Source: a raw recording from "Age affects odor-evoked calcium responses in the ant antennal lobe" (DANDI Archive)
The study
The authors image the antennal lobe of living clonal raider ants (Ooceraea biroi) by volumetric two-photon microscopy, and ask whether odour coding differs between nurse-like ants about two weeks old and forager-like ants about two months old.

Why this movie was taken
It is one of many recordings across ages, odours (five general odorants, two alarm pheromones, solvent) and concentrations (3% or 48% in paraffin oil). This is a 61-day-old clonal line B worker given 3% 4-methyl-3-heptanone, an alarm pheromone, triggered from 2.4 to 7.4 s. GCaMP6s reports calcium in Orco-positive olfactory sensory axons in the glomeruli. Right lobe; up is lateral, right is anterior, though the picture may be rotated or mirrored. Top row: mean of 4 planes 25-70 µm deep; bottom row: 85-130 µm. Left: fluorescence, with separate contrast for each row. Right: dF/F against the first 3 volumes (dark grey no change, brighter a rise, black a fall). 40 volumes, 1.21 s apart, 0 to 47.18 s; 0.385 µm per pixel. Only 8 of 33 planes are used, so some glomeruli are missed. Frames are aligned in x and y only: depth shifts can cause flicker or mottling, and bleaching slow dimming. It was not chosen for what it shows and may be uneventful.

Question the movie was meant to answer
Does calcium in the sensory axons of this older ant change around the odour period, and if so where and when?

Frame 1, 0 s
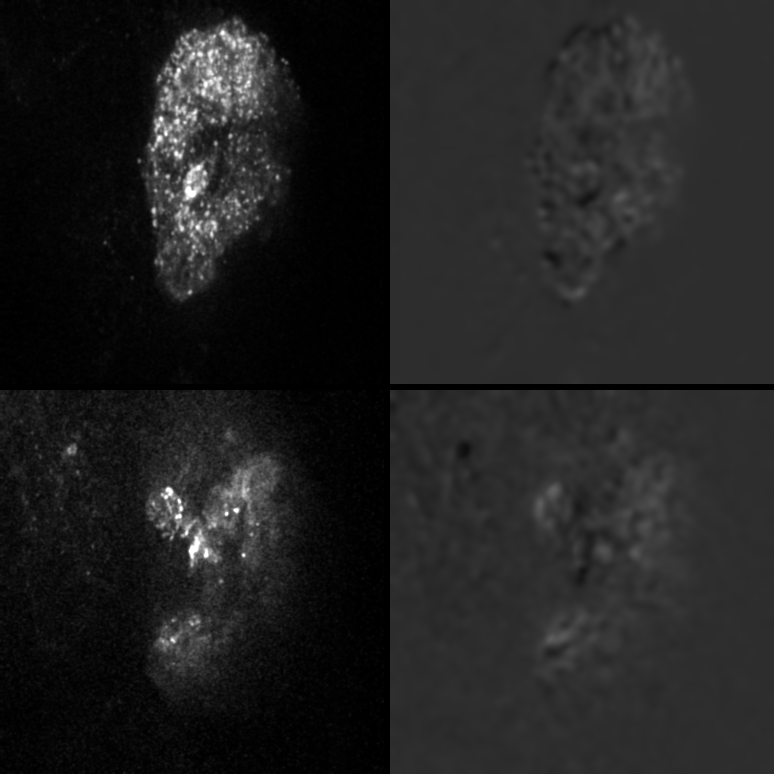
The sensory axons in this ant's right antennal lobe are at rest, about 2.4 s before the odour is triggered. Each axon comes from an olfactory neuron in the antenna. In ants and other insects, neurons expressing the same odorant receptor generally converge on the same glomerulus, where they synapse onto projection neurons and local interneurons. Odour binding opens the receptor-Orco channel in the antenna, spikes travel down the axon, and calcium enters its terminals; GCaMP6s reports that last, presynaptic step, with a decay slow enough to outlast the spikes. In the superficial planes the terminals form a dense, punctate neuropil packed with glomeruli, while the deeper planes hold a few separate clusters and a bright central knot, possibly axons bundled on their way to glomeruli. Resting brightness reflects indicator level and axon density as well as calcium, so the brightest glomerulus need not be the most active. Both depth ranges sit about 4 to 5% above the baseline mean, with the round and medial deep clusters nearer 7 to 9%; a rise shared so widely before any odour more likely reflects tissue position or early bleaching than firing of one receptor class. The test is whether 4-methyl-3-heptanone, an alarm pheromone, raises calcium in a few glomeruli or many in this forager-aged worker.

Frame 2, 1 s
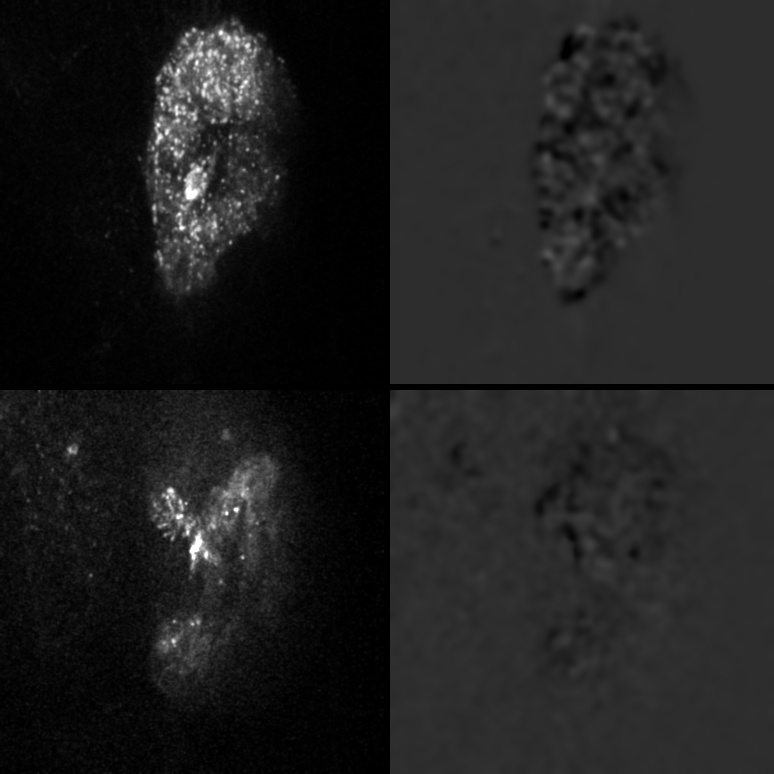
The sensory axons are still at rest, a little over a second before the odour is triggered, and no glomerulus shows a convincing calcium change. Calcium entering the terminals of one receptor class should brighten a whole glomerulus and then fade over seconds. Instead, the whole lobe dims by about 7 to 8% from 0 s in both depth ranges, while the superficial neuropil breaks into fine light and dark specks with dark patches along its lateral and medial margins. A fall shared by all depths, with speckle at fixed puncta, fits terminals sliding slightly out of the imaged planes as the living brain moves, perhaps with haemolymph pumping or muscle contraction, though the movie cannot identify the source.

In the deep planes, the cluster that looked faintly raised at 0 s now has a dark edge, which supports movement rather than firing. This sets the background: a pheromone response should fill a glomerulus, exceed these swings of several per cent and persist across several volumes.

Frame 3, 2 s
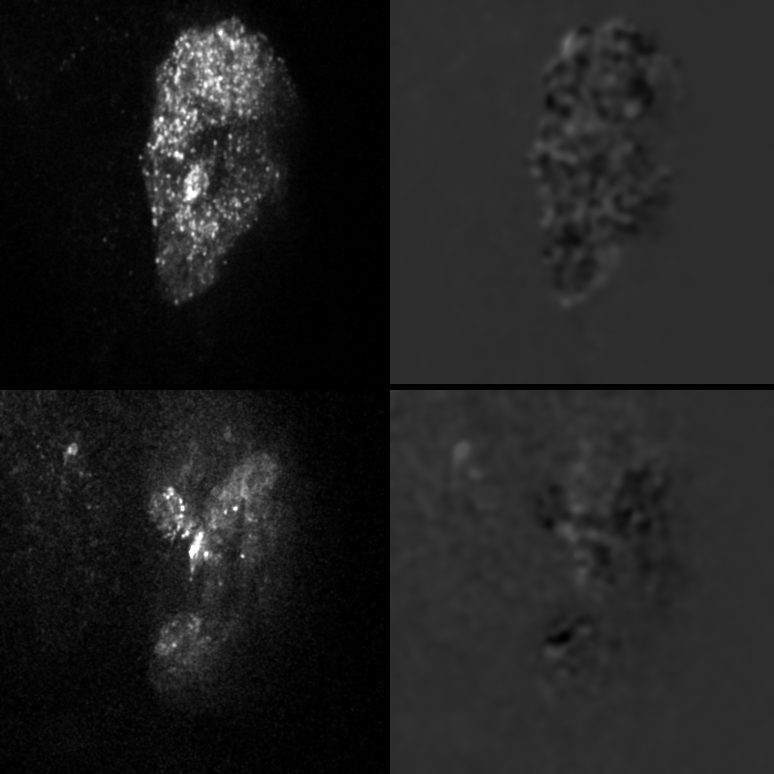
The sensory axons still show no odour response as the valve is triggered. That is expected, because the odour must travel to the antenna, open receptor-Orco channels and drive spikes before calcium builds up in the terminals, and this volume coincides with the trigger.

What changes is the sign of the speckle. The medial tip of the superficial neuropil, dark at 1 s, now has a pale rim around a darker interior, and the small isolated spot posterior to the deep clusters goes from dark to slightly bright. The deep anterior cluster dims in patches, and the medial one gains a dark fleck beside a light one. Such reversals within about a second, at edges and without a whole glomerulus filling, fit tissue shifting in depth better than firing. They are also partly built in, since these three volumes form the baseline and their deviations must roughly cancel. Spontaneous activity in a few axons cannot be excluded.

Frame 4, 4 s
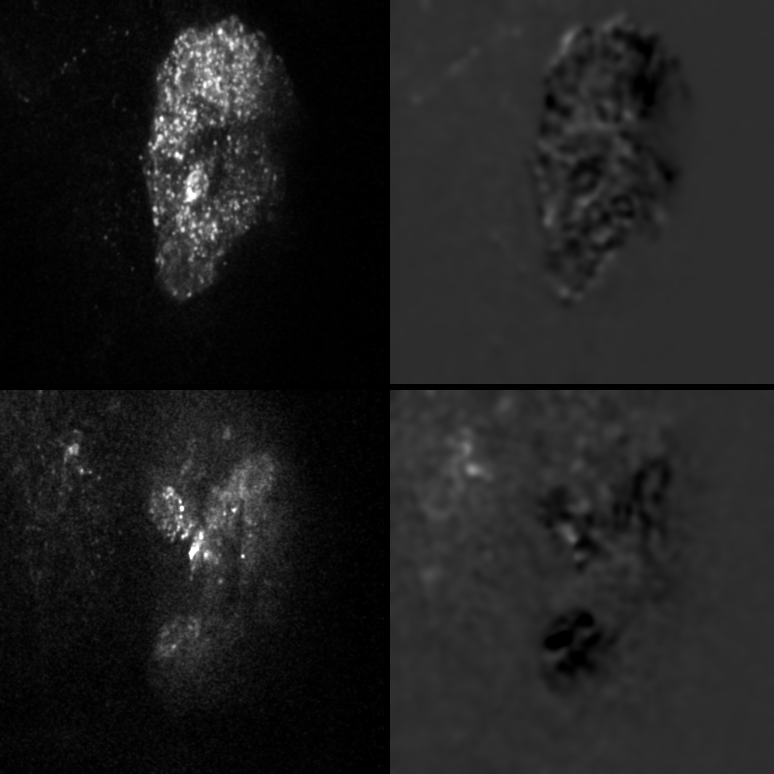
The sensory axons do not yet show a clear calcium rise, about 1.2 s after the odour was triggered. The deep medial cluster dims by about a fifth across most of its extent, leaving an outline of puncta, and the anterior-lateral margin of the superficial neuropil darkens by a similar amount, so the lobe has probably shifted or tilted in depth. Reduced firing or presynaptic inhibition could contribute to the medial loss, but its patchiness makes that less likely.

Outside the glomeruli, posterior structures begin to brighten. A thin beaded process beside the superficial neuropil is about four times brighter than before the trigger, and in the deep planes short branches appear beside the small posterior spot, which stays where it was. They could be entering the imaged planes, or their calcium could be rising soon after the trigger; one volume cannot separate these. The ant may also be moving in response to the stimulus, though the timing could be coincidence, and an early response in the lobe could be masked.

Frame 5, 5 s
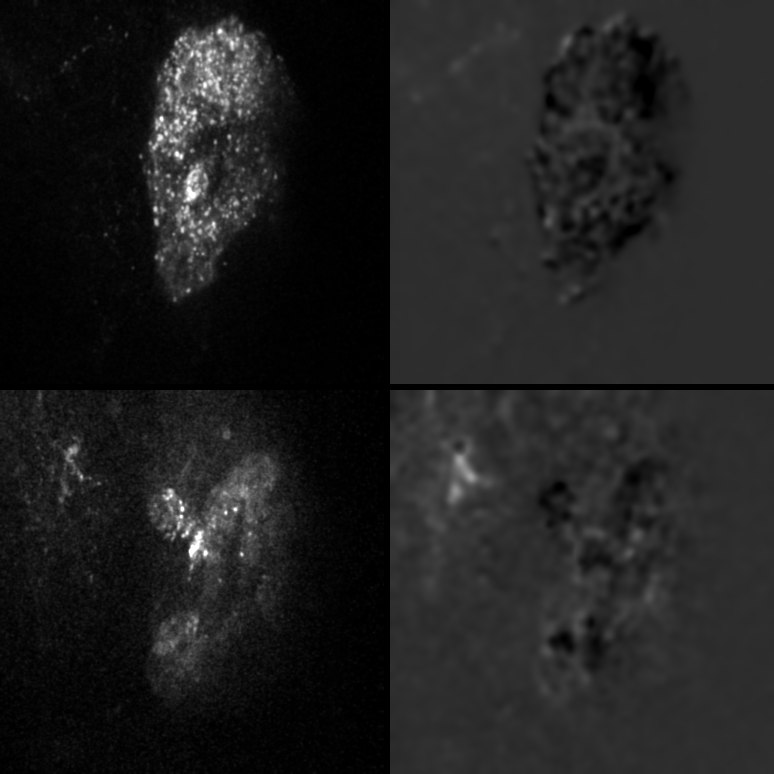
About 2.4 s after the trigger, with the stimulus still on, the sensory axons show no glomerulus filling with calcium, but the processes outside the lobe go on brightening. The posterior spot now looks like a small body bearing branches. The body has stayed in place while its branches have grown to roughly four times their signal before the trigger, and the superficial beaded process, at another depth, climbs with it. Calcium filling these processes is as plausible as a structure moving into the planes; their identity is unknown.

Inside the lobe, movement remains the better reading. The deep medial cluster regains nearly all its mean signal, but as a broader patch with a faint pale outline beyond its old medial edge and two dark spots left inside, as a different slice would look; this return during the stimulus also argues against presynaptic inhibition. Superficial terminals lose signal more widely, especially anteriorly and medially, while their puncta stay largely in place. Tilt probably explains most of this; a real calcium fall cannot be excluded.

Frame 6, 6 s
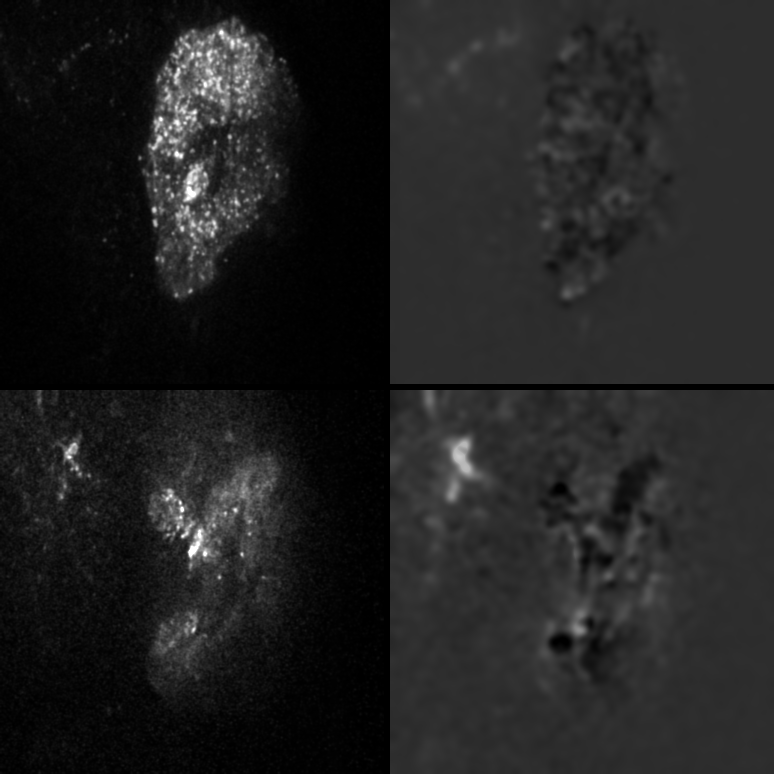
About 3.6 s after the trigger, with the odour still on, the sensory axons show no clear calcium rise in any glomerulus, while the posterior processes outside them keep brightening. The beaded superficial process and the branched deep one are each several times brighter than before the trigger. The superficial terminals meanwhile regain nearly all the signal lost at 5 s and return close to their starting pattern, yet the beaded process in the same planes is brighter still. A shift of the whole tissue would not explain that, so calcium in these processes now looks the more likely reading, although local movement outside the lobe is possible.

The recovery of the superficial terminals within one volume argues against bleaching as the main cause of their earlier loss. The medial tip and a small ring in the anterior-medial neuropil are no more than flickering. The deep tissue has not returned with it: the anterior cluster keeps a dark streak, and the medial one pairs a compact loss with an adjacent gain, as displaced puncta would.

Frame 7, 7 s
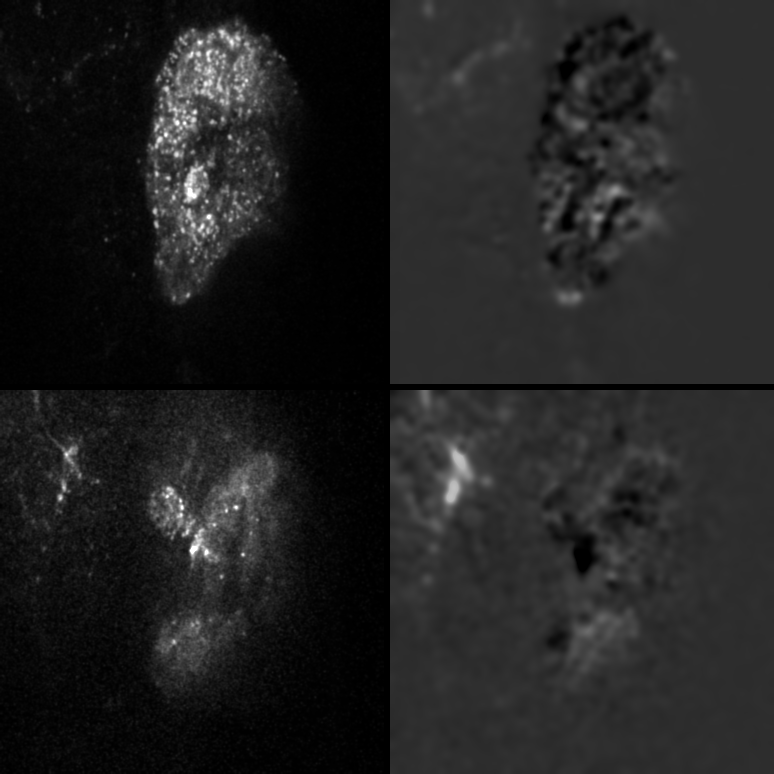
At about 4.9 s after the trigger, just before the odour ends, the posterior branched process is near its brightest, and the deep medial cluster shows its first broad rise, about 10% on average. The branches now show finer, longer side processes than at 6 s, which fits calcium filling a branched cell, although its body dims somewhat, so a small depth shift also changes which part is seen. A body with branches inside the brain would not be an olfactory sensory neuron, whose soma lies in the antenna; it may be another cell type carrying the indicator.

In the medial cluster the signal spreads diffusely and anteriorly, with a loss left at the posterior edge, so newly exposed neuropil could explain it; a weak calcium rise would need to persist in place. The central knot loses about 14% while changing from a compact body to a forked one, as a bundle cut at another level would. Superficial terminals darken again laterally while the medial tip brightens at its margin, so the lobe is still moving.

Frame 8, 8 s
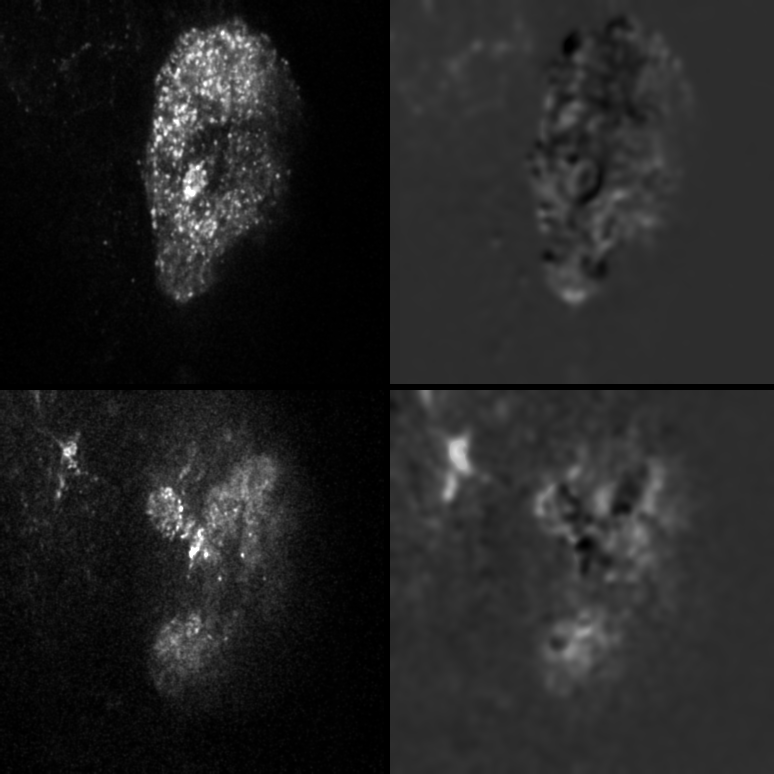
The odour ended about a second ago, and the whole deep part of the lobe brightens, about 16% above baseline. The medial cluster leads with a rise near 30%: about five sixths of it gains clearly, largely over the same terminals, leaving little of the earlier posterior loss. This is the best candidate so far for a late presynaptic calcium rise, and GCaMP6s would outlast the stimulus. The round cluster, anterior cluster and diffuse signal between them rise together, however, so a lobe-wide shift in depth could lift them all, and the paired gains and losses within the round and anterior clusters show that some displacement is present.

The posterior processes are also at or near their peak, about four to six times their early level. The superficial terminals look most like they did at 0 s, when the beaded process beside them was barely visible, so a return of the tissue to one depth cannot by itself explain its brightness. The medial tip gains strongly, partly at its edge, and a dark crescent beside the brightest glomerulus suggests a slight displacement there.

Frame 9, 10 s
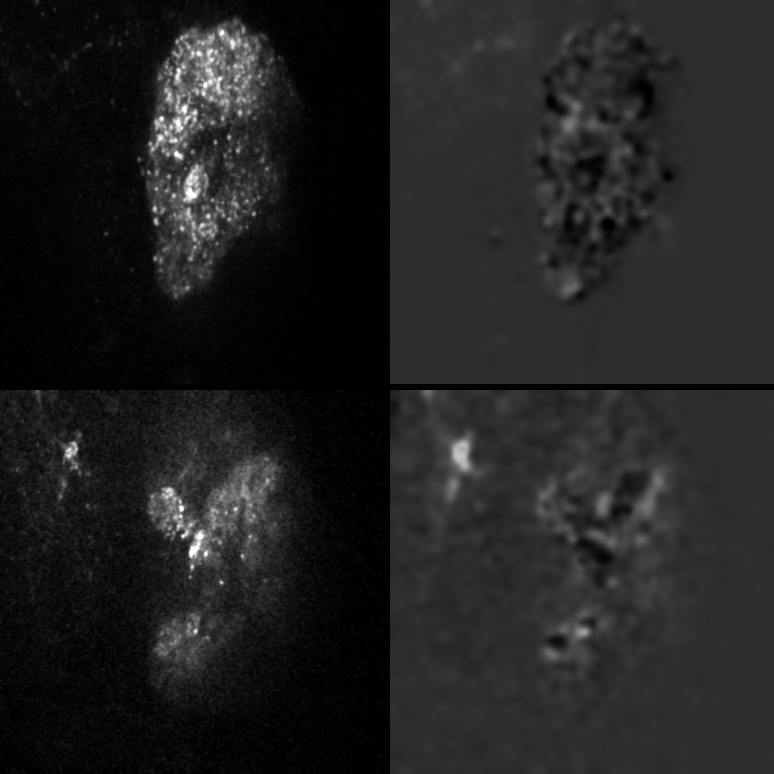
About 2.3 s after the odour ended, the sensory axons of the deep medial cluster have lost most of their rise, from about 30% to 10%. Calcium clearance after the stimulus could contribute, but a response held by GCaMP6s should fade evenly over the same terminals. Instead the cluster is left with a sharp dark spot beside small bright ones, as displaced puncta would leave, which weakens the late response without excluding a small one.

The superficial terminals change in the same interval: their anterior and medial gains give way to fine dark mottling. Loss in both depth ranges at once suggests the whole lobe shifted again. The medial tip remains raised but now has a dark anterior flank, which favours a displaced edge over firing.

The posterior processes behave differently. The beaded and branched ones fade together and gradually, by about a fifth, while the branched cell's body stays in place. A shared slow fade after the stimulus is what declining calcium would give. The central knot is back near its baseline level overall, though with displaced bright and dark parts.

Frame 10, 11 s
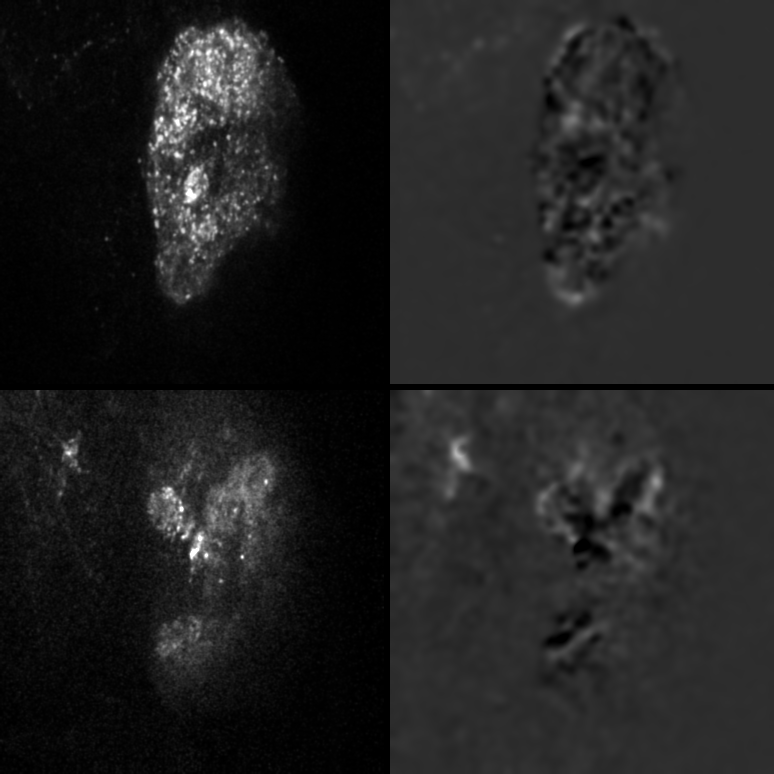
About 3.5 s after the odour ended, no glomerulus shows a clean calcium rise; the lobe has probably moved again, and parts are now cut at a different level. In the deep medial cluster, which has fallen slightly below baseline, the small bright spots seen at 10 s give way to parallel dark and pale bands along one diagonal. A decaying presynaptic signal would dim the terminals together, whereas banding suggests that streaks of terminals or axons were displaced.

The central knot loses signal again, with the loss reaching into the adjoining edges of the round and anterior clusters, while those clusters keep pale outer margins. In the superficial neuropil, the medial tip's rise becomes a thin rim as the tip extends outward by about 2 µm, with another faint rim laterally, so its edge has shifted.

The posterior branched and beaded processes dim together again and are now a little over half their peak. Their smooth, parallel decline, against the lobe's erratic changes, favours falling calcium over exit from the imaged planes, though local movement cannot be excluded.

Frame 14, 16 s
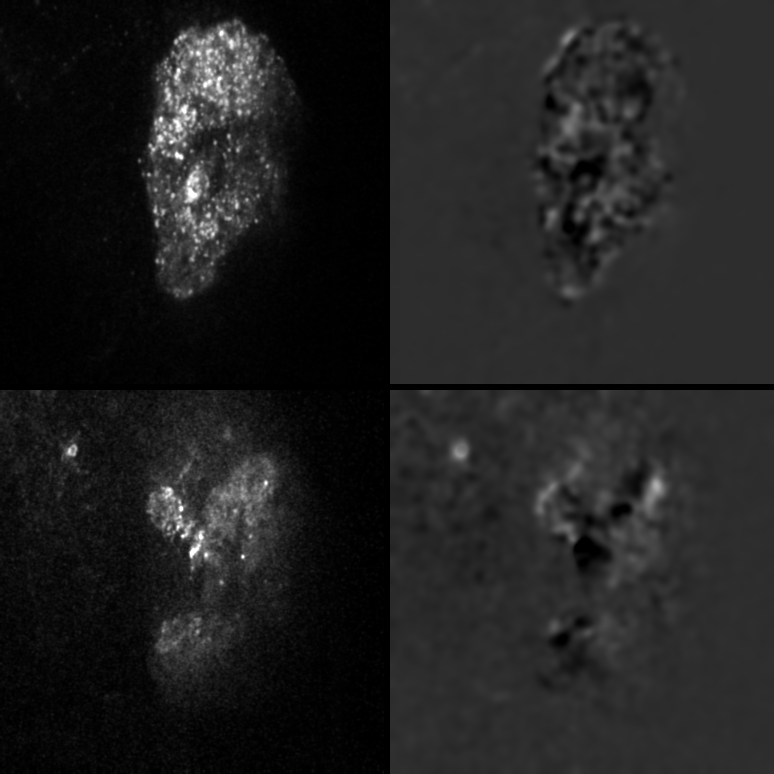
The lobe moves more slowly over these five seconds and seems to settle at a new depth, while no sensory-axon glomerulus fills with calcium up to about 8 s after the odour ended. The deep pattern largely holds from volume to volume: the round cluster keeps its pale posterior rim, the anterior cluster its dark interior and bright anterior margin, and the central knot a compact loss. Such stable pairs fit a lasting displacement; a presynaptic response held by GCaMP6s should instead have faded by now.

The posterior processes do fade. The branches dim step by step almost to their starting level, and the beaded process beside the superficial neuropil sinks with them, even though the lobe itself is steady. That favours decaying calcium over gradual exit from the imaged planes. A small ring remains where the branches met; it was already there as a spot before the odour and could be a cell body with a dim nucleus, though this is a guess.

In the medial cluster, the diagonal bands break into smaller dark patches without a renewed rise. The superficial medial tip's rim shrinks, while dark patches beside the brightest glomerulus persist, so a small local calcium fall cannot be excluded.

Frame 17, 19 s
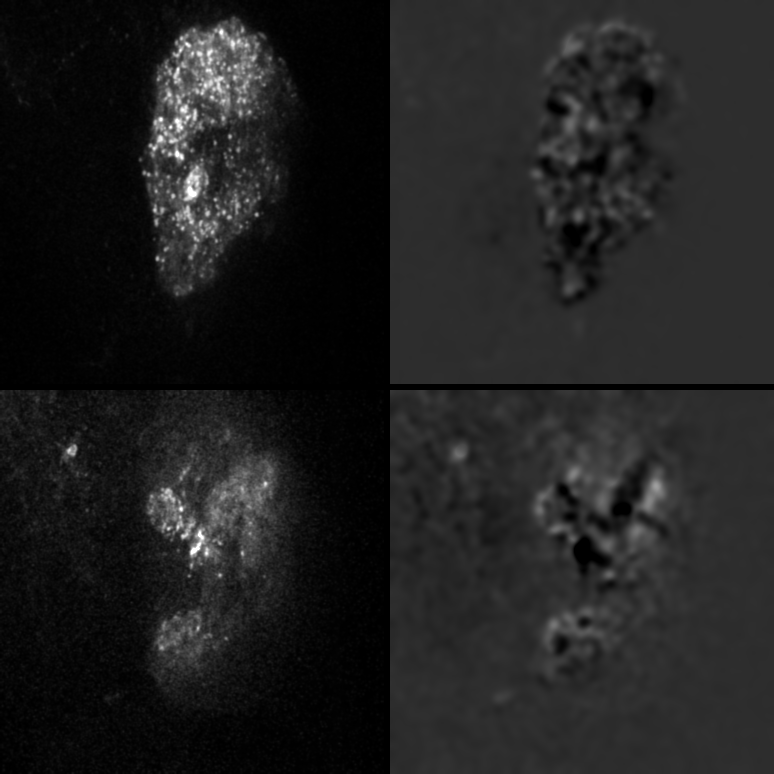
The sensory axons show no odour-locked calcium rise up to about 12 s after the odour ended; instead the medial part of the lobe probably shifts again, so the settling I described at 16 s was only a pause. The deep medial cluster, still mostly dark at 17 s, gains a pale rim at 18 s and a pale meshwork around two dark spots by 19 s, while its terminals resolve into sharper puncta. Neuropil entering the imaged planes would do this. Spontaneous firing in those axons cannot be excluded, but it should brighten the same terminals without leaving such holes.

Above it, the superficial medial tip loses signal around a pale centre, and the small ring of terminals medial to the brightest glomerulus breaks up, which suggests a shared displacement. The central knot's loss persists, and the anterior cluster keeps its dark streak beside a bright margin, so the older offset remains. The posterior processes have completed their fade: the beaded one is back at its starting level and the branches are almost gone, while the body remains as a bright point.

